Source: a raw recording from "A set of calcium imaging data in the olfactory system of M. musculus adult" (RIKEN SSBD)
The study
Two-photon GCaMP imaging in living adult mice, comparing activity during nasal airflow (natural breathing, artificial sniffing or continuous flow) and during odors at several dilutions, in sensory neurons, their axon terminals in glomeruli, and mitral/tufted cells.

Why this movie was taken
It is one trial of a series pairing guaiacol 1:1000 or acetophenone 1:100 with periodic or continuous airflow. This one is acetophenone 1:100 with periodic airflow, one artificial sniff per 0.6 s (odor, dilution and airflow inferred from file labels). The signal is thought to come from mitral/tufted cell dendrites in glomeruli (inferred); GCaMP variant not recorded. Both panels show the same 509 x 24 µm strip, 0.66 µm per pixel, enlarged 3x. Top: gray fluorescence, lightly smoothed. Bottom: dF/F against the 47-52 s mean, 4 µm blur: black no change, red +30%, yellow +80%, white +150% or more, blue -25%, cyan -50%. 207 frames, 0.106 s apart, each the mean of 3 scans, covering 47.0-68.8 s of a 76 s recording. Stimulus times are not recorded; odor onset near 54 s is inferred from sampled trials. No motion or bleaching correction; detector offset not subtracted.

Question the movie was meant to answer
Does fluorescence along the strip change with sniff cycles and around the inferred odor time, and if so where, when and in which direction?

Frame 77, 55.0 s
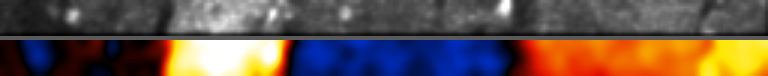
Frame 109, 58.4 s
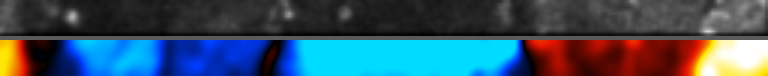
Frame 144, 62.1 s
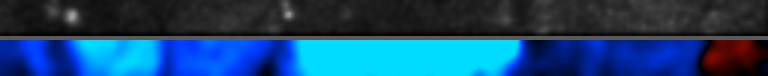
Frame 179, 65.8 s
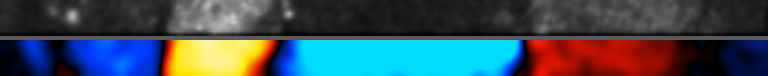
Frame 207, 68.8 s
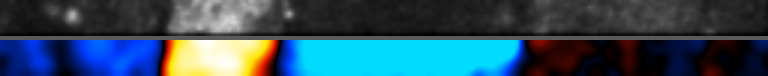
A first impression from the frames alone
Glomeruli seem to recover in the reverse of the order in which they were silenced. Seen: the centre falls first (below its mean at 55.0 s, near -45% at 55.7 s). The outer territory rises briefly, returns to its mean by 55.0 s and is about 30% low at 55.7 s. The narrow one lasts until about 57 s. Recovery runs the other way: narrow from about 63 s, outer pulsing weakly by 65.8 s, centre not by 68.8 s. Inference: one graded variable, such as odor concentration in the mucus relative to each receptor's sensitivity, could set both times, so the most sensitive inputs are blocked first and released last. The continuous-airflow trial cited in the notes, where the centre is excited strongly before suppression, fits the centre being a sensitive responder. Three glomeruli in one trial is weak evidence for a rule.

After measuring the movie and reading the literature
First silenced, last back: true for three glomeruli
In one recording of a mouse's smell centre, three neighbouring regions fell silent one after another during a strong odor and returned in the opposite order, but other regions break the pattern, so it is not a shown rule.

The tests that would make this a rule cannot be run: there is one acetophenone periodic trial, no dilution series, no axon-terminal recording and no stimulus trace. The one trial able to test it supports it only in part.

In that one trial, 3 of 3 named territories do what the first reader saw. The centre falls below baseline at 55.0 s, the outer at 55.6 s and the narrow at 57.4 s; after the odor ends near 60.3 s the narrow returns first (62-63 s), the outer next (pulses from about 63 s), and the centre not by 68.8 s. Sniff averaging did not create the order: single frames give 55.36, 56.0 and 57.48 s for silencing and 63.4 s, 65.31 s and never for return. It is sensitive to definition, holding in 40 of 60 settings. The excerpt matters too: it ends before the centre returns, so its place as last is a lower bound. The strip shows only a small part of the bulb. Neighbours moving in opposite directions argue against focus or bleaching (inference).

The centre is not merely switched off. After odor onset it closely follows its course under continuous airflow, where it bursts and goes dark; ordinary sniff pulses hide that burst here. The narrow territory does not simply recover; it overshoots, with pulses about ten times larger than before odor and at another phase, so its return may be rebound or residual odor.

The likeliest account is loss of receptor-neuron input under strong stimulation. The same centre follows every sniff during guaiacol, so silence depends on odor. Site and mechanism are untested; inhibition within the bulb remains possible.

A single variable setting both times is doubtful. In the main trial 18 of 21 pairs of territories are inverse, but among the five silenced during odor 8 of 10 are, two are not, and one of the five merely follows the narrow. The rank correlation is -0.92 with one measure and -0.53 with another. Under continuous airflow the silencing order repeats and the narrow alone turns up, briefly; centre and outer tie as unreturned. Exact reversal appears in 7 of 60 settings, the correlation is -0.46, and the right territory, silenced last, stays near half its baseline. Guaiacol trial 48 gave the opposite sign, from different events. Initial excitation size does not predict silencing order.

The source paper could not be read. The nearest paper opened shows burst-then-silence in receptor neurons, mainly in knockouts; slow peripheral habituation of glomeruli is also known. What is left as new is a mirrored order in three territories of one trial.

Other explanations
1. Independent kinetics per glomerulus, reversal a coincidence: about 0.45 for the ordering alone. For: exact reversal of three has chance 1/6; right territory in trial 41; 20 of 60 settings fail. Against: silencing order mostly repeats with continuous airflow.
2. Lateral or feedforward inhibition in the bulb: about 0.2. For: centre pauses after guaiacol offset. Against: silence outlasts the neighbours' odor responses; a glutamate-imaging study found little mitral/tufted suppression without reduced glutamate. Not excluded.
3. Receptor antagonism or inverse agonism: about 0.1. Against: excitation precedes silence.
4. Narrow's return is rebound or a residual-odor response, not release of a block: about 0.5, compatible with the main explanation. For: tenfold pulse overshoot, changed phase. If so its return time is not the same variable as outer's.
5. Artefact (focus, bleaching, display, averaging): below 0.03 for the silencing and returns; up to about 0.1 for the centre-outer silencing gap, which is near one sniff and partly set by threshold and indicator decay.

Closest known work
Nearest opened: PMC7198493 (passages read): receptor neurons burst then fall silent by depolarization, also to mechanical puffs, and recover; but in OMP knockouts, single cells, with no ranking of times.
PMC4585128 (passages read): mitral/tufted GCaMP2 glomerular responses fall after 30 s of odor and recover over minutes, attributed to the periphery; change uniform across glomeruli at moderate concentration, unlike here.
PMC8059884 (passages read): mitral/tufted suppression goes with reduced glutamate input; no inverse order in passages read.
PMC4672005 (passages read): adaptation in mitral/tufted units; no such order in passages read.
PMC7335155 (passages read): receptor antagonism in mixtures.
PMC6666444 (Lecoq 2009): tried, not open; may be nearer than any of these.
Left as new: only the mirrored order of silencing and return in three territories of one trial, not found in print in ten searches.

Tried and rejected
Excitation size as predictor of silencing order: fold rises of centre, narrow, outer and right in the continuous trial are similar (3.4, 3.2, 2.8, 3.3), yet silencing runs from about 56 to 61 s. This also counts against a simple sensitivity reading. Pulse-amplitude thresholds at 25% of own baseline are unstable where baseline pulses are tiny. Phase correlation failed to register trial 41 (215 px, pattern changed); bright landmarks match within a few pixels. A hidden late pulse in the centre: none found. Guaiacol as a dilution surrogate: different odor, not a dose test. Spot272 as a fourth independent case: rejected, it correlates 0.91-0.92 with narrow.

